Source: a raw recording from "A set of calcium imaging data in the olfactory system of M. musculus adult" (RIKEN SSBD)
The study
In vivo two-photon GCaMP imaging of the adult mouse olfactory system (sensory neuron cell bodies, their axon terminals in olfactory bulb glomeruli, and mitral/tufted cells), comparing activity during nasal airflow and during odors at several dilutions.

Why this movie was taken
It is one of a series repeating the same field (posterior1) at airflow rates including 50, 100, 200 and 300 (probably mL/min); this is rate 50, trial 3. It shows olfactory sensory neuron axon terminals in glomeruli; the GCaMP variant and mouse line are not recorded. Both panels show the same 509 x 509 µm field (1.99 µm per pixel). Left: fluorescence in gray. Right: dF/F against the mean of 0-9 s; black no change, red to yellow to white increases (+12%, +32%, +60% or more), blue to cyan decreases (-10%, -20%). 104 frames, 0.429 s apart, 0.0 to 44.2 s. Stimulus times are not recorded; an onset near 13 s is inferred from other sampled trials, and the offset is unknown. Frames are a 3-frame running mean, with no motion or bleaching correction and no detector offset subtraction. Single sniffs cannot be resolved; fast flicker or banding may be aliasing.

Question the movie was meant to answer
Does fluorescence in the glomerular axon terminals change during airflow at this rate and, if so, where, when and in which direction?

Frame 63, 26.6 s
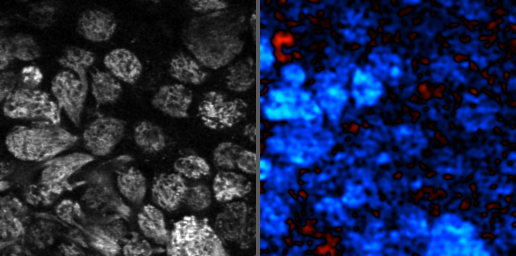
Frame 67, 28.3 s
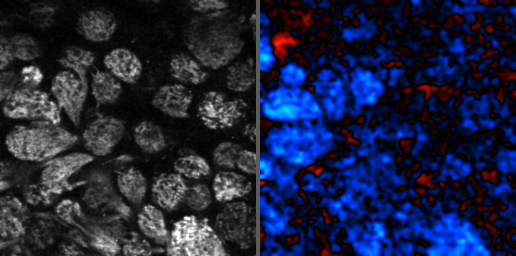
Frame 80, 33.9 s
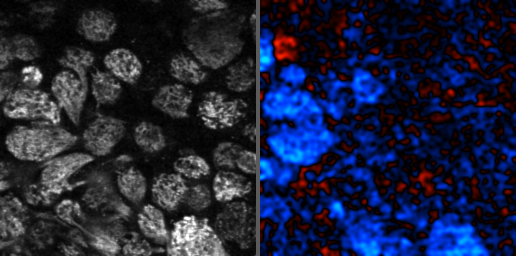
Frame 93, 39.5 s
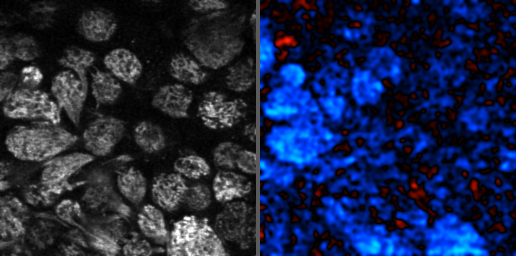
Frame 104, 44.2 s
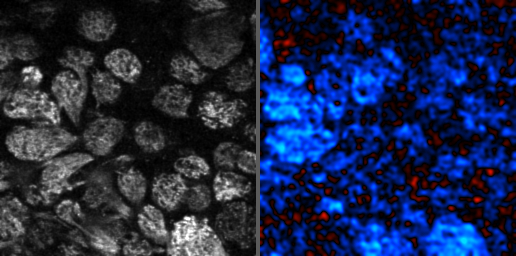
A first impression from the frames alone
A delayed, long-lasting rise begins near the probable end of airflow beside a persistently suppressed neighbour. Seen: no rise during the main 13-17 s response, then a partial rise of about 15-25% from about 25.3 s that lasts in weaker form to the end, while the neighbour at the edge is dimmed from about 16 s. From the notes: the rise repeats in three other rate-50 trials and more weakly at rate 200. Inference: an offset response, rebound after reduced firing, delayed trace odor, or slow odor arrival in one receptor group. The rise never fills the glomerulus fully.

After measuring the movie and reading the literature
One smell-input cluster brightens as airflow ends
In one imaged field, a single dim cluster of smell-sensor nerve endings did not brighten while air was blown at low rates but brightened at about the time the air probably stopped, and stayed brighter for about 20 seconds, in all four low-rate trials examined.

Sensory neurons sharing an odorant receptor send their axons to the same glomerulus, so a change confined to one glomerulus usually means a change in one receptor group. What decides between explanations here could not be tested: there is no flow log, no second flow duration and no no-airflow trial.

What is seen is one dim glomerulus near the upper-left edge. In the main movie it follows a field-wide dip during the probable airflow, then brightens to 12-13% above baseline (20% in its upper half) and is still +9% at 38-44 s. The rise is present in 4 of 4 low-rate movies measured (three at rate 50, one at 100; +13 to +20%), weak in 200_1 (+7.5%) and not detectable in 300_2 (+2.3%). In three of the four no matching patch of the field rises as much; in 50_2 the field rises too, and 0.4% of patches do.

The averaged rise reaches half height at 23.6-24.9 s whichever reference is subtracted. Glomeruli active at higher rates begin falling at 22.5-24.5 s by two methods, so the steep part matches the probable end of flow. An earlier estimate of 20.6 s depended on the reference, but a foot of a few percent before 23 s appears with all of them. The foot suits a slow or delayed response as well as a release.

The first reader's rebound is not supported. This glomerulus shows no clear suppression of its own during flow, and the rise is weakest at the rates where the edge neighbour is suppressed most. The fall with rate rests on one movie each at 100, 200 and 300, with unknown recording order. The neighbour's persistence varies: it largely recovers in 50_2.

Could processing make it? A three-frame mean can shift onset by about half a second, not create 20 s of signal. A quarter-pixel lateral shift changes the region by about 1%, and the movie with the largest shift has no rise. Axial movement is not excluded. The repeated pattern inside the glomerulus is weak evidence, since it also correlates with movies that barely rise. The unsubtracted detector offset leaves percentages uncalibrated.

An OFF-type release (0.4) and a slow trace-odor response (0.35) are nearly tied. OFF responses are established in bulb interneurons, where varied durations proved them, and in mitral/tufted glomeruli; both papers favour bulb circuits. What is left as new is a late rise in one sensory-terminal glomerulus in airflow trials. I found no such report, but the source paper could not be read. Several logged flow durations with filtered air would decide it.

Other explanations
(1) Slow or delayed trace-odor response in one receptor group, or odor lingering when flow stops: about 0.35. For: one glomerulus, lasts about 20 s, foot before the inferred end, no clear prior suppression. Against: weak or absent at high flow, unless flow dilutes or washes odor away. Untested.
(2) Recovery or overshoot of basal activity, including local or centrifugal presynaptic disinhibition, or a contribution from non-sensory processes (mouse line not recorded): about 0.15. Untested.
(3) Motion or focus change: about 0.07. For: lateral shifts up to 0.26 px; field-wide late rise in 50_2. Against: 0.25 px changes the region by 0.8-1.3%; 300_2 has the largest shift and no rise; 50_4 has the smallest (0.08 px) and a rise. Axial movement was not measurable and is not excluded; a fixed internal pattern could also come from fixed structure.
(4) Bleaching, clipping, averaging or display: about 0.03. Bleaching lowers signal; 0.2% of region values near zero in the main movie. The 3-frame mean can shift onset by about half a second only and cannot make a 20 s rise. The detector offset is not subtracted, so percentages for this dim region are not calibrated.

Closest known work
Nearest: PMC3578271 (passages opened). Mouse juxtaglomerular neurons with OFF responses, proved offset-locked by varying odor duration; authors argue OFF and inhibited signals arise in the bulb and say inhibited signals had not been seen in receptor terminals. Same: calcium rise at stimulus end. Differs: interneurons and odor. Left as new, if the labelled structures are purely sensory terminals: a late rise in one sensory-terminal glomerulus in airflow trials, weaker at higher rate.
PMC13066794 (passages opened): long-lasting OFF responses in mitral/tufted glomeruli; says sensory activity largely ceases after odor offset and that pure OFF responses are seldom observed in insect receptor neurons. Differs: output cells, odors.
PMC13116878 (passages opened): basal glomerular map partly driven by airflow; no airflow-end rise in passages read.
PMC7335155 (passages opened): sensory terminals, mixture antagonism; no such rise in passages read.
PMC9352350 (passages opened): sensory input maps clipped at zero with an early window, so would not show it.
PMC8270923 (not opened; abstract): differing activity inside single Xenopus glomeruli. Inagaki 2020 (inhibited sensory neurons) was seen only as a reference in a check.

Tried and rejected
Rejected or made unlikely: lateral motion; bleaching and clipping; mirror of the edge neighbour (its suppression is deepest at 200-300, where the rise is weak or absent, and it recovers in 50_2 while the rise persists); suppression-then-rebound (not shown). Corrected: my 20.6 s onset depended on the reference; other choices give up to 25.3 s. Not resolved: axial movement, recording order as a confound of the rate trend, fixed delay versus offset. Measurements against: 50_2 field-wide rise; 200_1 and 300_2 not above the field's spread; pattern correlation is also 0.47-0.69 for 200_1 and 300_2 pairs, where the rise is weak or absent, so it may partly reflect fixed structure and is weak evidence of a response.

